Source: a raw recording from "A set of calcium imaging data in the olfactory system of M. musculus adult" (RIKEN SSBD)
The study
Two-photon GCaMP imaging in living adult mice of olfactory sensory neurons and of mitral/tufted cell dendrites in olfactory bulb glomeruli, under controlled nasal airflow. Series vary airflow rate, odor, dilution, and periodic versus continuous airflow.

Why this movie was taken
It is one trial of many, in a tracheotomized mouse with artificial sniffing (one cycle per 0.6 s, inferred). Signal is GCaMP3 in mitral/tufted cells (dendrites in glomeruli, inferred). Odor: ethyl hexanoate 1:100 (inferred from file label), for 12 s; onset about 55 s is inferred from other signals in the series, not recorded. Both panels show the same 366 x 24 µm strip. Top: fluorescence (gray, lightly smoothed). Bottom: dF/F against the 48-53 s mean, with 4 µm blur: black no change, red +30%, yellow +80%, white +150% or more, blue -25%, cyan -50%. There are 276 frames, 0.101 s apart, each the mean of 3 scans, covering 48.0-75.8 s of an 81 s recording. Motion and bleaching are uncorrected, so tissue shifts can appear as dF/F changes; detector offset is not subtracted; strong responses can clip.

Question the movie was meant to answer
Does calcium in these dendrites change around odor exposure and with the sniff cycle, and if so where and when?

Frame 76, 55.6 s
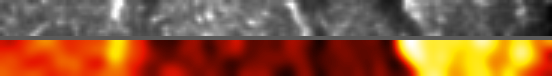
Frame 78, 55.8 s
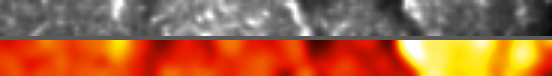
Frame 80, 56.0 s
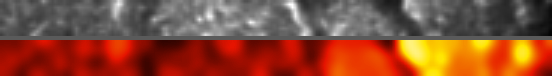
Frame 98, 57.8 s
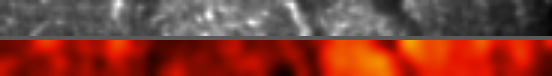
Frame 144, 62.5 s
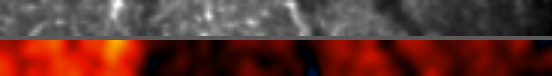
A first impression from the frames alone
Late glomerulus appears to run in near antiphase to the first responder, possibly through most of the odor. Seen: in the second sniff the late glomerulus reaches about 40% (55.9-56.0 s) while the first responder falls to 20% and the tuft to 19%. In the sparse later frames it is high when the first responder is near its trough (61.4, 63.9 s) and low when the first responder is near its crest (62.3, 64.7, 65.4 s). The notes called its rhythm weak after 57.6 s and its course a wander. These frames suggest part of the wander may be a sniff-locked opposite-phase signal. Inference: late or slow receptor input, or excitation cut short on each sniff by lateral inhibition from strongly driven neighbours. A slow response seen through GCaMP3 lag could also look like antiphase. Known from other work: different glomeruli can respond at different phases of the sniff.

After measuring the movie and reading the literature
Part of late glomerulus pulses opposite first responder
In one recording of a mouse's smell centre, one late-responding spot pulsed nearly half a sniff out of step with the first responder in the first four odor sniffs counted, and afterwards only part of that spot did so (13 of 15 sniffs), weakly.

What could not be tested comes first. There is one trial of one strip, with no receptor-input imaging, repeat, airflow control or pump trace. The cause is therefore untested, and the count of glomeruli is one.

The question is whether a late-responding glomerulus pulses opposite to the first responder through most of a 12 s odor. As stated for the whole glomerulus, it is not confirmed. From 57.6 to 66.6 s only 8 of 15 sniffs fall within 60 degrees of antiphase, where chance gives 5. The locked amplitude is 1.5% (p 0.09), about 1% of the variance. An injected 4% rhythm would have been found. The slow wander noted by the first reader is mostly just that.

The early part is confirmed. In 4 of 4 early sniff cycles the whole glomerulus lies within 60 degrees of antiphase, at a mean lag of 146 degrees, or 240 ms. The centre glomerulus lags by about 59 degrees and the right tuft by 31, so the late glomerulus is the last of a graded series. Its onset is 0.47 s after the first responder's.

A narrower late part also survives. In the right lower core, 13 of 15 later sniffs are within 60 degrees of antiphase, with 4.3% amplitude and mean lag 197 degrees. I picked this core from a phase map. A null that repeats the choice over 675 rectangles gives p 0.005, but only two of four split-cycle tests are significant. The rhythm is gone after odor while the centre glomerulus still follows the pump. Averaging, gamma, filtering and saturation do not produce it, nor does lateral motion. Spill from neighbours has the wrong phase, but could flatten the rest of the glomerulus and so fake a subdivision.

A single slow calcium decay adds less than 90 degrees. Late receptor drive is the simplest account: the glomerulus already locks later than the centre one in clean air. Inhibition from earlier glomeruli remains possible; the rise at odor offset fits release or slow washout.

The nearest paper opened, PMC7378796, already shows different and odor-dependent sniff phases in mitral and tufted cells; PMC12236928 shows suppression of late glomerular channels. What is left as new is this one instance, and a possible phase shift of its core relative to the centre glomerulus from 58 to 146 degrees (p 0.0006, uncorrected for choice; whole glomerulus p 0.06). Iwata and colleagues 2017, the probable source, could not be read. Repeat trials and continuous flow would settle it.

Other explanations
(a) Excitation cut on each sniff by lateral inhibition (about 0.3, may coexist). Seen: core is low at L crests (-0.039+-0.008) and high at troughs (+0.041+-0.014); the late glomerulus rises to about 0.5 at 67.2-67.8 s after L and R collapse, as release would. Against: correlation only; R, C and L phases are not separable as the source; slow odor washout also fits the offset rise.
(b) Slow indicator alone (0.05). A single slow decay adds at most 90 deg (46-85 deg for tau 0.1-1.0 s); same sensor everywhere. It may add to a true delay.
(c) Motion (0.03). Sniff-rate shift about 0.01 px; locking absent after odor while C still follows the pump. Axial motion was not measured directly.
(d) Out-of-focus spill (below 0.05 as cause). Wrong phase; subtracting it keeps lag 197-212 deg and raises amplitude. It could, however, create the apparent split between core and flat part by cancelling a rhythm there, so that split is not shown to be biological.
(e) Chance. Not excluded for the whole ROI after 57.6 s (p 0.09). For the core about 0.07: selection-corrected p 0.005, but only 2 of 4 splits significant.

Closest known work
Nearest opened: PMC7378796 (passages). Two-photon GCaMP6f shows receptor and mitral/tufted activity locked to sniffs, tufted and mitral cells at different phases, and odor changing the phase of putative mitral cells. Same: different sniff phases, odor-dependent phase. Differs: single cells, natural breathing, phase advance rather than later phase. Left as new: only this instance, a late glomerulus near antiphase to another in one strip, with the late rhythm confined to part of it.
PMC6597857 (passages): artificial inhalation, diverse latencies, feedforward inhibition proposed for long latencies, rare suppression. Differs: mostly 0.25 Hz single inhalations, cells.
PMC12236928 (preprint, passages): cells of late-activated glomeruli suppressed by earlier ones for over 180 ms; close to rival (a). Differs: first-sniff latency rank, awake.
PMC3610170 (passages): sniff-locked glomerular M/T signals under anesthesia; no opposite-phase glomerulus in passages read.
PMC4267717 (passages): timing perception, background.
Iwata et al. 2017: not opened.

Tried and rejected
Against the reading: whole-ROI antiphase after 57.6 s not established (p 0.09-0.17; 8 of 15 sniffs), although injected 4% antiphase is recovered at p 0.0002 and 2% at p 0.036. In the first six later sniffs (57.6-61.4 s) whole-ROI R is 0.30, lag 115 deg. Peaks of the wander: R 0.52, p 0.06. Upper part of the glomerulus: p 0.7. Two of four split tests about 0.07. Phase shift of whole ROI p 0.06. One autoregressive surrogate gave p 0.01 for whole-ROI sniff power, but a neighbouring frequency reaches 0.028 against 0.031, so I do not rely on it. Checks failed for code reasons.
Could processing have made it? Averaging 3 scans attenuates the sniff rate by 5% and leaves 5.9 samples per cycle. With or without gamma inversion or high-pass, core lag stays 191-197 deg, R 0.68-0.79; no saturated pixels in core or L. No identical consecutive frames. The strip is one focal plane of 24 um, so the core is a slice of a glomerulus. The colour panel was not used.

